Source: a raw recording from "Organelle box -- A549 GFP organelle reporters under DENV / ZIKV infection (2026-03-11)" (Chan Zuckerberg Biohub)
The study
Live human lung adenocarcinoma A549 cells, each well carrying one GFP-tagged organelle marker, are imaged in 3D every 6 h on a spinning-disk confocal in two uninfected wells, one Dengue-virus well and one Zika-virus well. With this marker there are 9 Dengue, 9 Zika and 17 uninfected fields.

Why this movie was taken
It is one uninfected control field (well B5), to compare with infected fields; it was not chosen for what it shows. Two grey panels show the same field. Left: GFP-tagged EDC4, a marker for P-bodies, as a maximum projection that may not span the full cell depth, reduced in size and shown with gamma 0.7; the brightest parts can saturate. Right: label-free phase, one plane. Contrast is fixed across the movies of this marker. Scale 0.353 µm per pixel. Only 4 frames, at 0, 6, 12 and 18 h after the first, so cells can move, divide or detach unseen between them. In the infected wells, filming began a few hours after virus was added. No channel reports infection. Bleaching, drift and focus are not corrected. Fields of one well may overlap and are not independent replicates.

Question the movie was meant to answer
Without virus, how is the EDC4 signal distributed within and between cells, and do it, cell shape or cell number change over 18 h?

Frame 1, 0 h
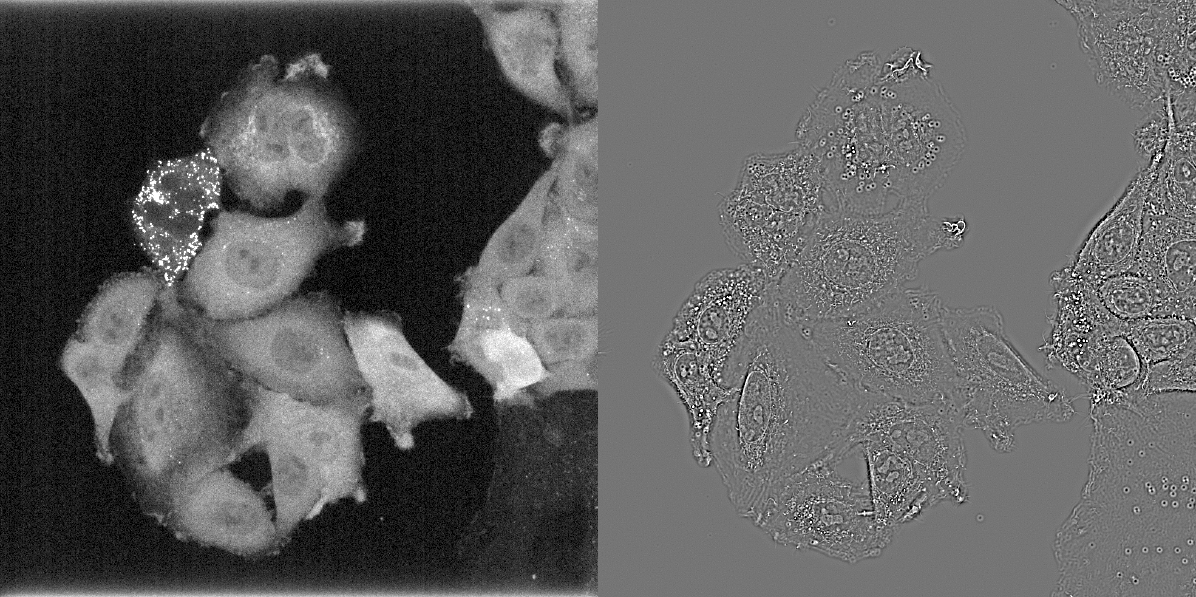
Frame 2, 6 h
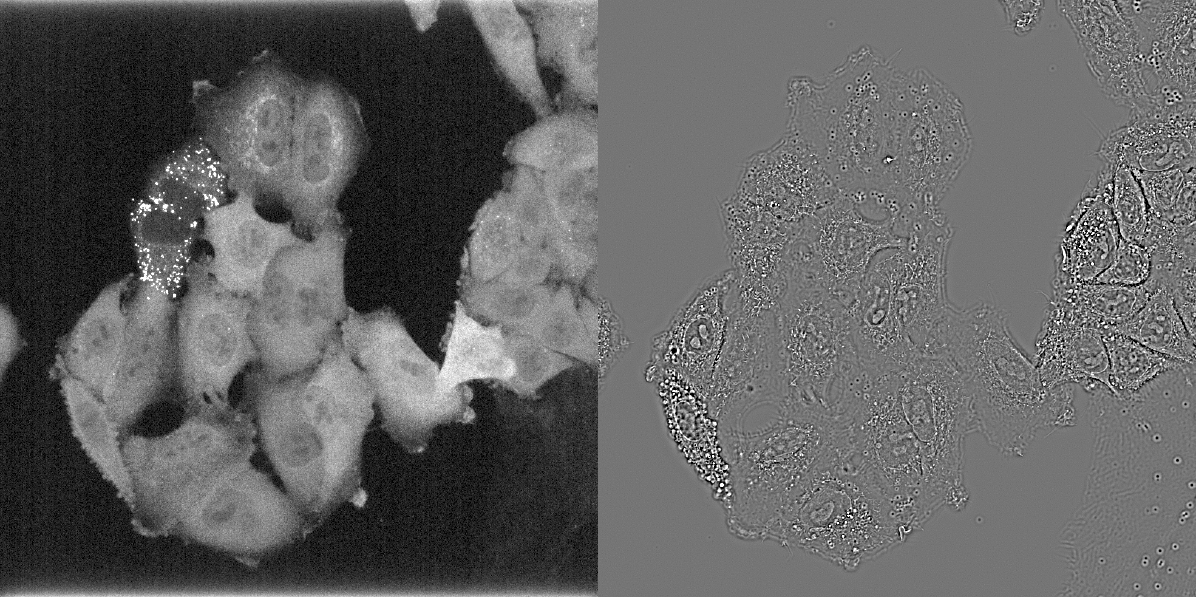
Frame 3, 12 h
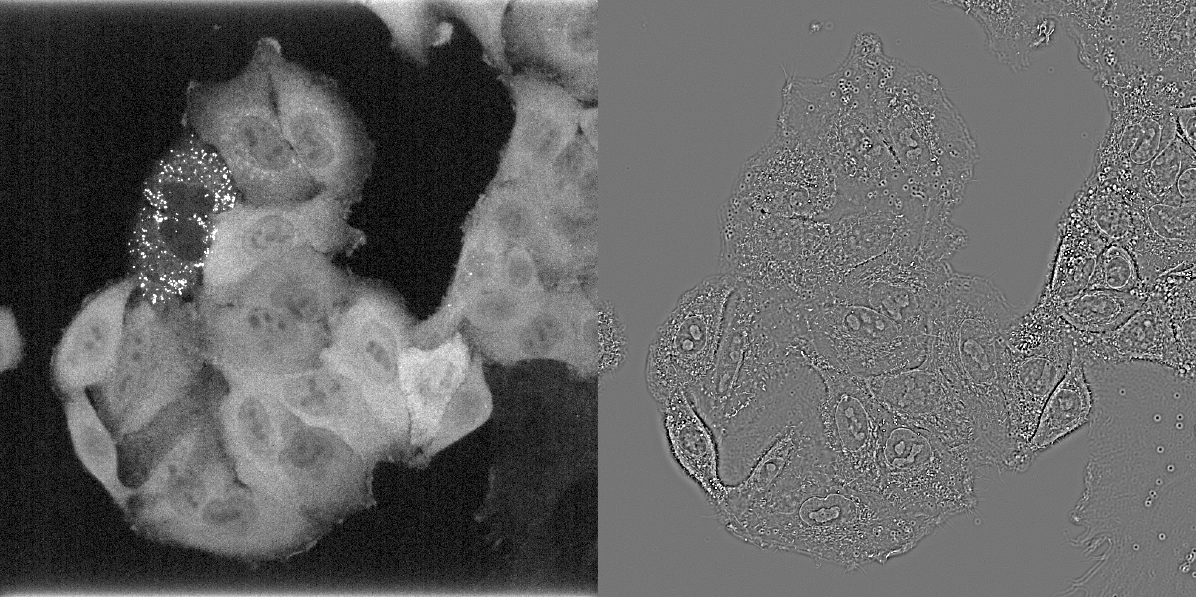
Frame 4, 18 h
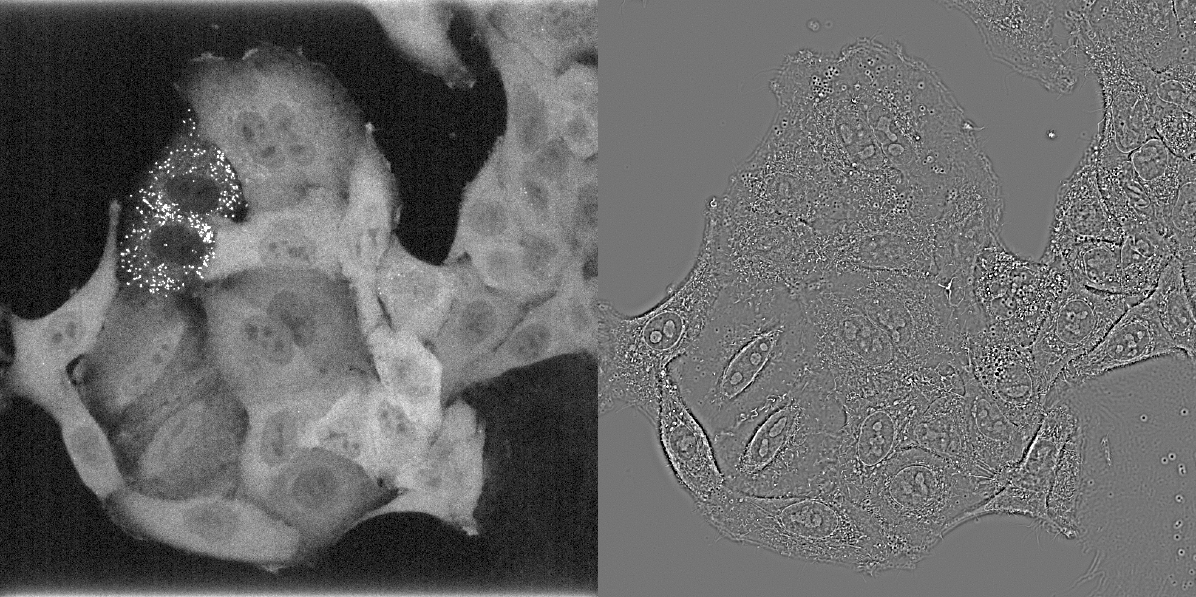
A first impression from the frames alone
A lasting granular EDC4 state in which the diffuse cytoplasmic and nuclear pools are both very low. Seen: at all four times one patch holds dense bright granules, its cytosol is dim, and its two nuclear areas are darker than the nuclei of neighbouring cells. No neighbour touching it acquires the pattern. Inference: low diffuse signal in both compartments is what near-complete recruitment of tagged EDC4 into condensates or aggregates would give. It is also what a cell without the tag but with autofluorescent lysosomes would give. A state that lasts 18 h fits a stable, cell-intrinsic condition better than a brief stress response. In an infection study, such a cell could be misread as a virus effect.

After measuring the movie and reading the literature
Two granule-filled cells among evenly glowing uninfected neighbours
In one of six fields examined, an uninfected control, two adjoining cells keep more than a hundred very bright green granules between them and a dim background for 18 hours while their neighbours glow evenly; the movie cannot say whether the granules are P-bodies, clumps of tagged protein, or an organelle of a stray cell from another labelled line.

What cannot be settled comes first: nothing in this record identifies the granules. There is one fluorescent channel, and the other reporter wells could not be opened.

What is seen is firm. In an uninfected A549 field, a patch on the island's edge is packed with bright granules at 4 of 4 times. It is two adjoining cells. Together they hold 103-156 very bright spots; the rest of the field holds 0-4, and a second background estimate agrees. Compared with two measured neighbours, their nuclei are 2-5 times dimmer; cytosol is lower than in one neighbour. The diffuse signal is not absent: it exceeds that of a flat, apparently untagged cell in the field. No touching cell takes on the pattern. Maximum projection and clipping can merge and exaggerate granules, but cannot confine them to the same two moving cells.

No similar cell appears in 5 of 5 other movies, all frames viewed. The finding is therefore one pair in six of 35 fields, and no wider frequency is claimed.

A lasting property of these cells fits better than a brief stress, as the first reader said. Whether EDC4 has been gathered into the granules is open. Signal per area is 93-94% of the field's at 0-6 h, which suits recruitment, but about two-thirds at 12-18 h as the cells spread; clipping makes all of these lower bounds. Autofluorescence alone is less likely, because the dim cell has only faint specks, but that is one cell.

Two explanations are nearly tied. Stray cells from another line, such as LAMP1 or LC3B, would give many vesicle-like granules, some elongated; there is no direct evidence of carry-over. True EDC4 condensation or aggregation is the other; truncated EDC4 is known to form dots. I give 40% and 38%, a margin that means little.

One argument was weakened on checking. I had said that ordinary puncta fall in every field while these granules do not. A noise control shows that much of that count was noise; the net fall holds in 5 of 6 fields, not in one Zika field, and clipping could hide fading in the pair. Granules also failed to match phase structures, in a weak test.

The record has no paper. The nearest opened work reports about 4-7 P-bodies per cell and no memory of number across division (PMC3534667). What is left as new is a single unexplained pair. Its practical use is as a caution: a granular cell in an infected well need not be a virus effect.

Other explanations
1. Tagged EDC4 strongly gathered into P-bodies or aggregates, possibly from a variant fusion (about 38%, not separable from the leading idea). For: low diffuse pool in both compartments; signal per area 93-94% of the field's at 0-6 h, a lower bound; EDC4 lacking its N-terminus still forms cytoplasmic dots (PMC9987799). Against: 67-68% at 12-18 h (lower bound); published averages are about 4-7 or 2.3-7.9 P-bodies per cell, in other cell lines. Untested: FRAP, DCP1A, fusion sequence.
2. Untagged cells with autofluorescent lysosomes (about 14%). For: dim diffuse pool; a dim, probably untagged cell exists in this field. Against: that cell shows only faint specks (99.9th percentile 33-72); patch nuclei are 2-5 times brighter than it, though it is flatter and neighbour blur may add. One cell is not a full control.
3. Passing stress, mitotic or dying state (about 5%). Against: present at 4 of 4 times over 18 h, cells spread, phase looks healthy.
4. Imaging or projection artefact (about 3%). Against: pattern moves with the two cells and spares neighbours.

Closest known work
Nearest: PMC3534667 (opened, passages read): live GFP-Dcp1a cells; P-bodies dissolve in mitosis; 4±2 (G1 and G1/S) to 7±3 (S/G2) per U2OS cell with anti-Hedls (EDC4); no memory of number between mother and daughter. Same: P-body number followed in live cells. Left as new: only the sight of one granule-filled pair of unknown identity; their division was not filmed, so inheritance is untested.
PMC6828937 (opened, passages read): EDC4/DDX6 foci oscillate in Neuro2A cells, 2.3-7.9 per cell with the EDC4 antibody. Differs: fixed, synchronised cells.
PMC9987799 (opened, passages read): the C-terminal part of EDC4 forms cytoplasmic dots even after DDX6 or LSm14a depletion. Differs: transfection.
PMC4430274 (not opened; search result): EDC4/Dcp1a P-body assembly in macrophages.
PMC11037917 (not opened; search result): split mNeonGreen endogenous tagging.

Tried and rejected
- My own claim that ordinary puncta fall 2- to 10-fold in all six fields: narrowed. Negative-spot control shows heavy noise counts; net numbers end lower in 5 of 6 fields, not ZIKV_3, and are not monotonic in several (uninfected1_8: 69, 11, 4, 20; uninfected1_2: 42, -13, -3, 15).
- Bleaching: diffuse signal falls 8-23% in five fields and 40% in ZIKV_3. With thresholds scaled to diffuse level the fall remains in this field, but ZIKV_3 rises (2.0 to 13.0 net per 1000 um2, partly noise). Focus is not excluded.
- Conserved total as proof of recruitment: clipped, outline-dependent, two-thirds of field level at 12-18 h. Undecided.
- Granule match to phase organelles: no match, no positive control for granules; panels registered within about 4 px.
- First segmentation failed on panel width, redone.
- Ten literature searches found no report of such a cell.

